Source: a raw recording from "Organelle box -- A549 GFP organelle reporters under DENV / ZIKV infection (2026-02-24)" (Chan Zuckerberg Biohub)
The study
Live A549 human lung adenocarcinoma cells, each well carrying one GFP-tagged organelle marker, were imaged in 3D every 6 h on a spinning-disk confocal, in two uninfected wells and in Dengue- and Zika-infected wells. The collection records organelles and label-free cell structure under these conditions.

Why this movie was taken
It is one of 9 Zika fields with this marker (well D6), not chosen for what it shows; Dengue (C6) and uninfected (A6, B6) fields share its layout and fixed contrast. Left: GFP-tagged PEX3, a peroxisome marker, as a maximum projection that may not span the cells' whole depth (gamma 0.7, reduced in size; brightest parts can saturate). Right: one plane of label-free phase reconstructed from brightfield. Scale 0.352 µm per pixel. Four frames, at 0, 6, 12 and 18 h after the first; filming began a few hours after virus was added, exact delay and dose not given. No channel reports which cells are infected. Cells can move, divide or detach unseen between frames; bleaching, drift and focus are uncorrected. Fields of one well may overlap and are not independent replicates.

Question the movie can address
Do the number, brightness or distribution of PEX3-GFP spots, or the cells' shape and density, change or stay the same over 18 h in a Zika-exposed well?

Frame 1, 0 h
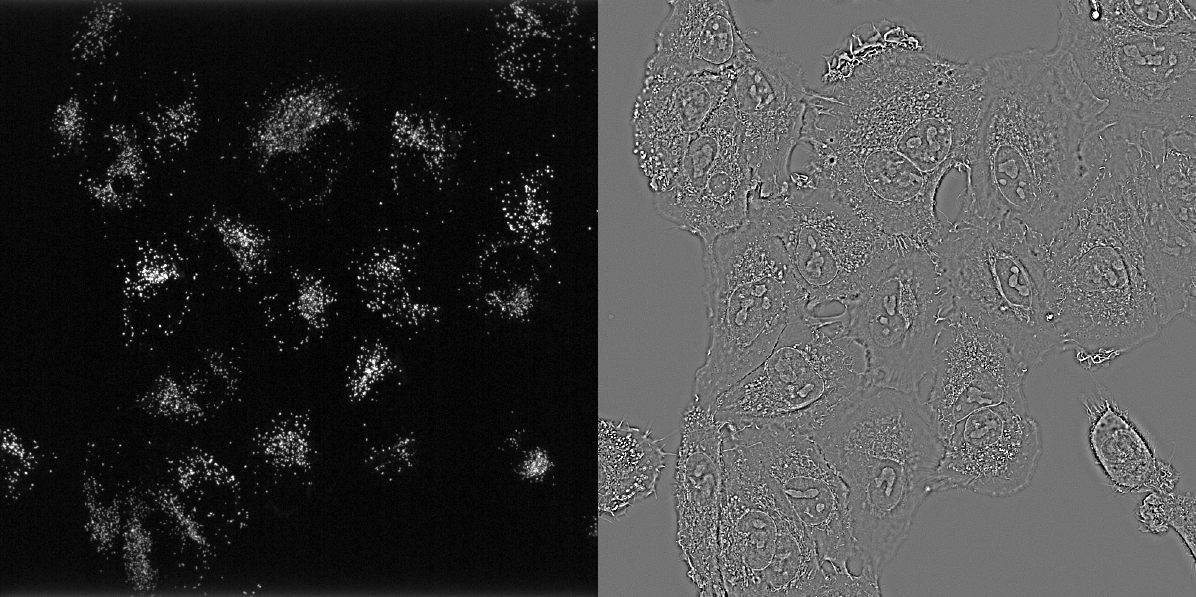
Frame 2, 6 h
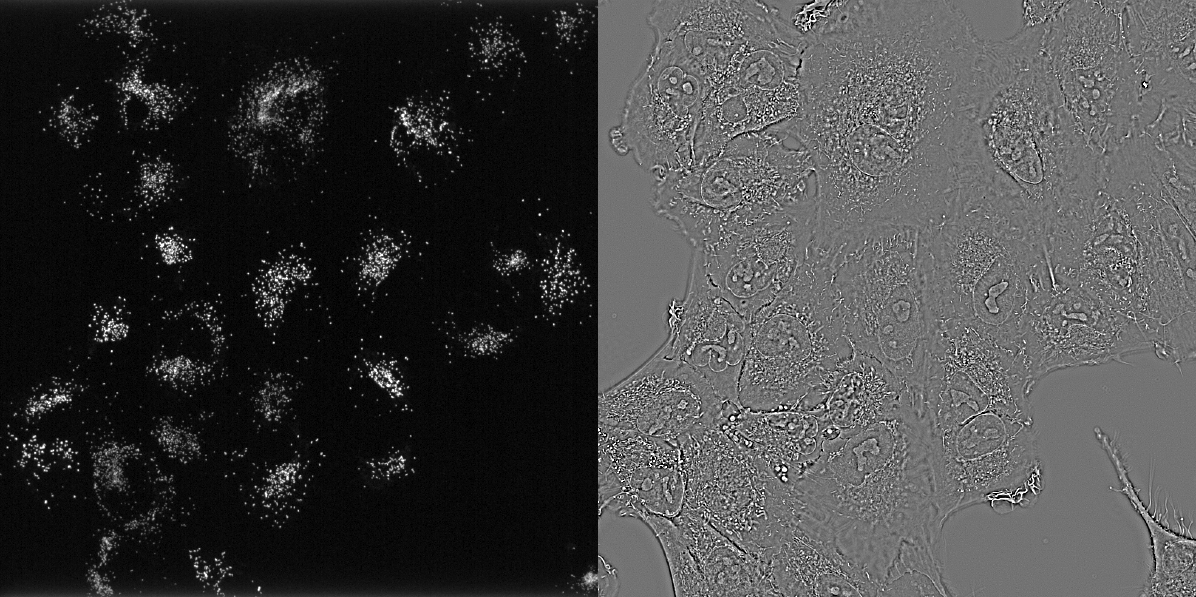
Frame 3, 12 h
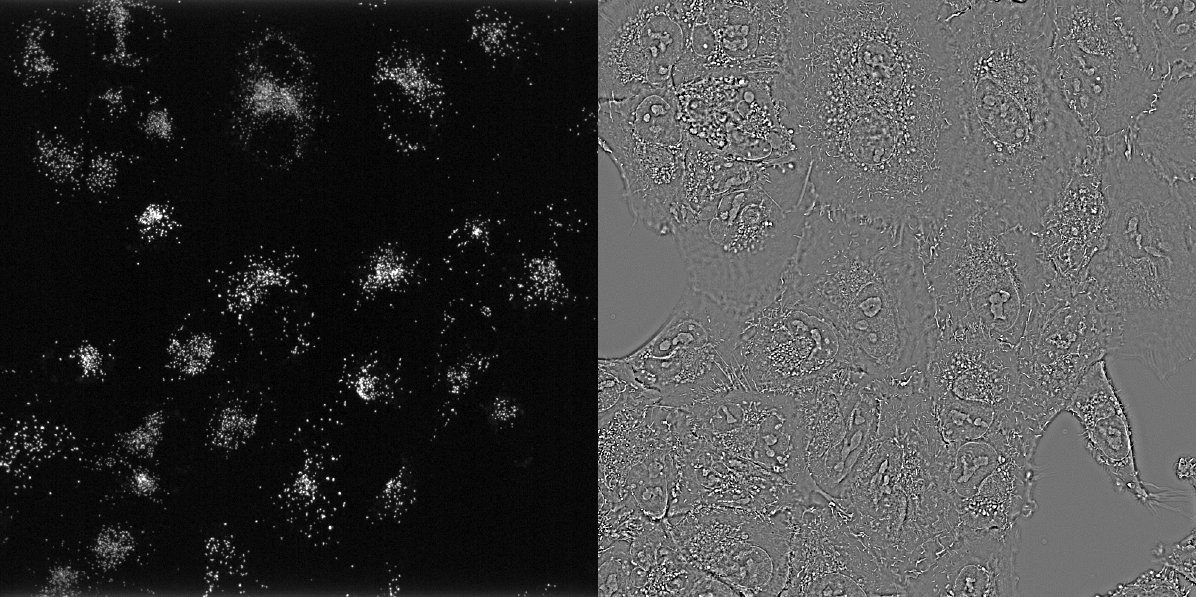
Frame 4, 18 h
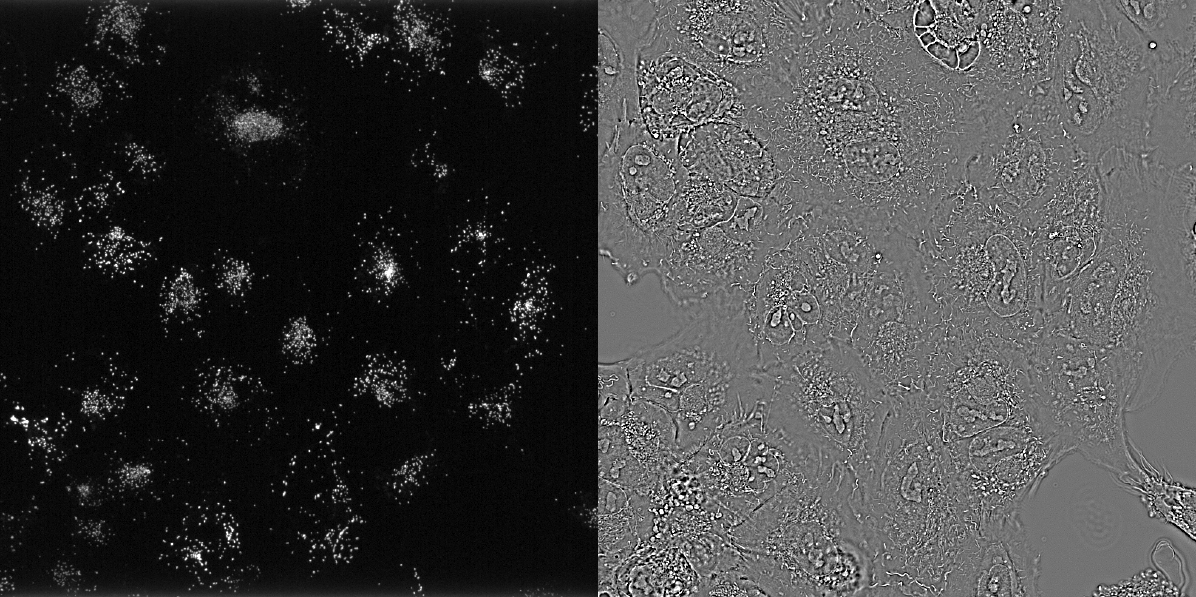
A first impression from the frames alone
Fine, dim peroxisomes collect into one compact oval between two separating nuclei. Seen: the broad one-sided field at 0 h becomes a curved band with a dense edge at 6 h, a patch between the nuclei at 12 h and a tighter oval at 18 h, while the periphery empties. The notes measure the area holding half the signal falling from about 190 to 90 µm² and the nuclei moving from about 15 to 26 µm apart between 0 and 12 h. Known: dynein carries peroxisomes toward microtubule minus ends, and peroxisome clustering can precede pexophagy. Inference: a shared or multiplied microtubule-organising centre may lie between the nuclei and focus the organelles there. The roughly one-quarter lower summed signal from 12 to 18 h leaves room for early turnover of the cluster, although crowding, bleaching or depth could also cause it. The steady direction over 18 h in a cell that does not divide is unusual for this field.

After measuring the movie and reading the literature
Peroxisomes gather between two nuclei, perhaps without virus
In one large two-nucleus cell, unusually spread peroxisomes draw into a patch between the nuclei over 18 hours, reaching only the compactness its neighbours already have; one large two-nucleus cell in an uninfected well also packs its peroxisomes, beside its nuclei, so the virus need not be the cause.

First, what could not be tested: the 3D stack is not available, and no marker shows centrosomes, microtubules, autophagy or infection. Cause and mechanism are therefore inference throughout.

What is seen is one cell. A large binucleate cell in the Zika well starts with its fine, dim peroxisomes in a broad field beside two touching nuclei and ends with them in a compact oval between parted nuclei. The area holding half the signal falls from 183 to 91 µm², and three window sizes agree. Three results go against the first reader's wording. The area holding 75% rises before it falls, and an automatic outline shows tightening only in the last step. The nuclei part in a single step between 6 and 12 h. At 18 h the cell is no tighter than the median cluster in the same frame, 0.61 against 0.64 of the signal within 8 µm: an unusually spread cell has become more ordinary.

Among five other movies I found, by eye, one comparable cell. It is in an uninfected well and also compacts, from 375 to 198 µm² between 12 and 18 h, with a third of its signal lost. Its patch is in the notch beside the nuclei, and the field edge cuts it. So compaction occurs in 2 of 2 cells, a place between the nuclei in 1 of 2. Zika is probably not needed, on one imperfect control. Two adjoining nuclear pairs, probably separate cells, keep clusters on their outer sides.

Could the projection have produced it? Not the change of position, which agrees with the phase image. It can lower the sum: simulated overlap removes 8-16% in this cell, against 26% seen. The rest may be depth, local bleaching, dimmer spots or loss, so early turnover is neither shown nor needed. Projection could also hide organelles stacked in depth. Saturation, global bleaching and defocus do not fit.

The best reading is ordinary juxtanuclear gathering while the nuclei rearrange. General crowding is a weak driver, since concentration rose clearly in only 3 of 6 movies. A viral compartment near the centrosome is known for Zika, and large vesicles surround this oval, so a viral contribution is not excluded. Published centrosome amplification moves organelles outward, against the multiplied-centre idea.

The nearest paper opened, PMC5888202, establishes microtubule-based peroxisome movement in mammalian cells. What remains new is a single sighting of peroxisomes moving from beside to between two nuclei. No paper accompanies the archive. Interest is low.

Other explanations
(1) Nuclei move and the mass is left in the gap, no active transport: 15%. For: the change of position coincides with the nuclear step. Against: tightening continues from 12 to 18 h with no further parting. It may act together with the leading explanation. (2) Zika-driven gathering at a juxtanuclear viral compartment: 10%. For: Zika viroplasms associate with the centrosome and Golgi; large phase vesicles surround the oval at 12-18 h, not obvious in the control cell. Against: 1 of 1 comparable uninfected cell compacts; no infection marker. (3) Early pexophagy: 3%. For: unexplained part of the signal fall, dimmer spots. Against: equal or larger fall in the uninfected cell; no autophagy marker. (4) Depth change or two overlapping cells in projection: 7%. Against: both nuclei in one spread cytoplasm with no boundary seen in phase. The 3D stack is not available, so not excluded. (5) Multiplied centrosomes as focus: no direct test; published amplification moves organelles outward.

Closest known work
Nearest opened: PMC5888202 (passages): mammalian peroxisomes move on microtubules by kinesin and dynein, MIRO1 an adaptor. Same: peroxisome positioning by microtubule transport. Different: no binucleate cell in the passages read. Left as new: only the sighting of peroxisomes moving from beside to between two nuclei in one cell. PMC8699624 (passages): Zika viroplasm associated with centrosome and Golgi, centrosome number unchanged in SNB19 cells; no peroxisome passage returned. PMC6678468 (passages): Zika lowers PEX3 and peroxisome numbers at 24-48 h; loss, not gathering. PMC10425843 (passages): centrosome amplification moves organelles outward; no peroxisome passage returned. PMC10916854 (not opened, abstract): dynein-tethered peroxisome distribution as a screen readout. Searches for peroxisomes or organelles between nuclei of binucleate cells gave no match.

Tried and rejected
Tests that could not be run: 3D signal sum and depth (only a projection is supplied); centrosome, microtubule, autophagy or infection markers (not recorded); an automatic census of binucleate cells (nuclei not segmented reliably; searched by eye). Rejected as sole causes: saturation, global bleaching, defocus; projection overlap for the whole signal fall (approximate because spots and densities come from the projection). Rejected as described: steady nuclear parting, exceptional compactness at 18 h. Virus as a requirement is disfavoured by one imperfect control cell, not excluded. The automatic territory at 0 h for the control cell captured only a fragment, so its outlined values are used; at 6, 12 and 18 h it gave 200, 319 and 131 µm², the same last-step fall.

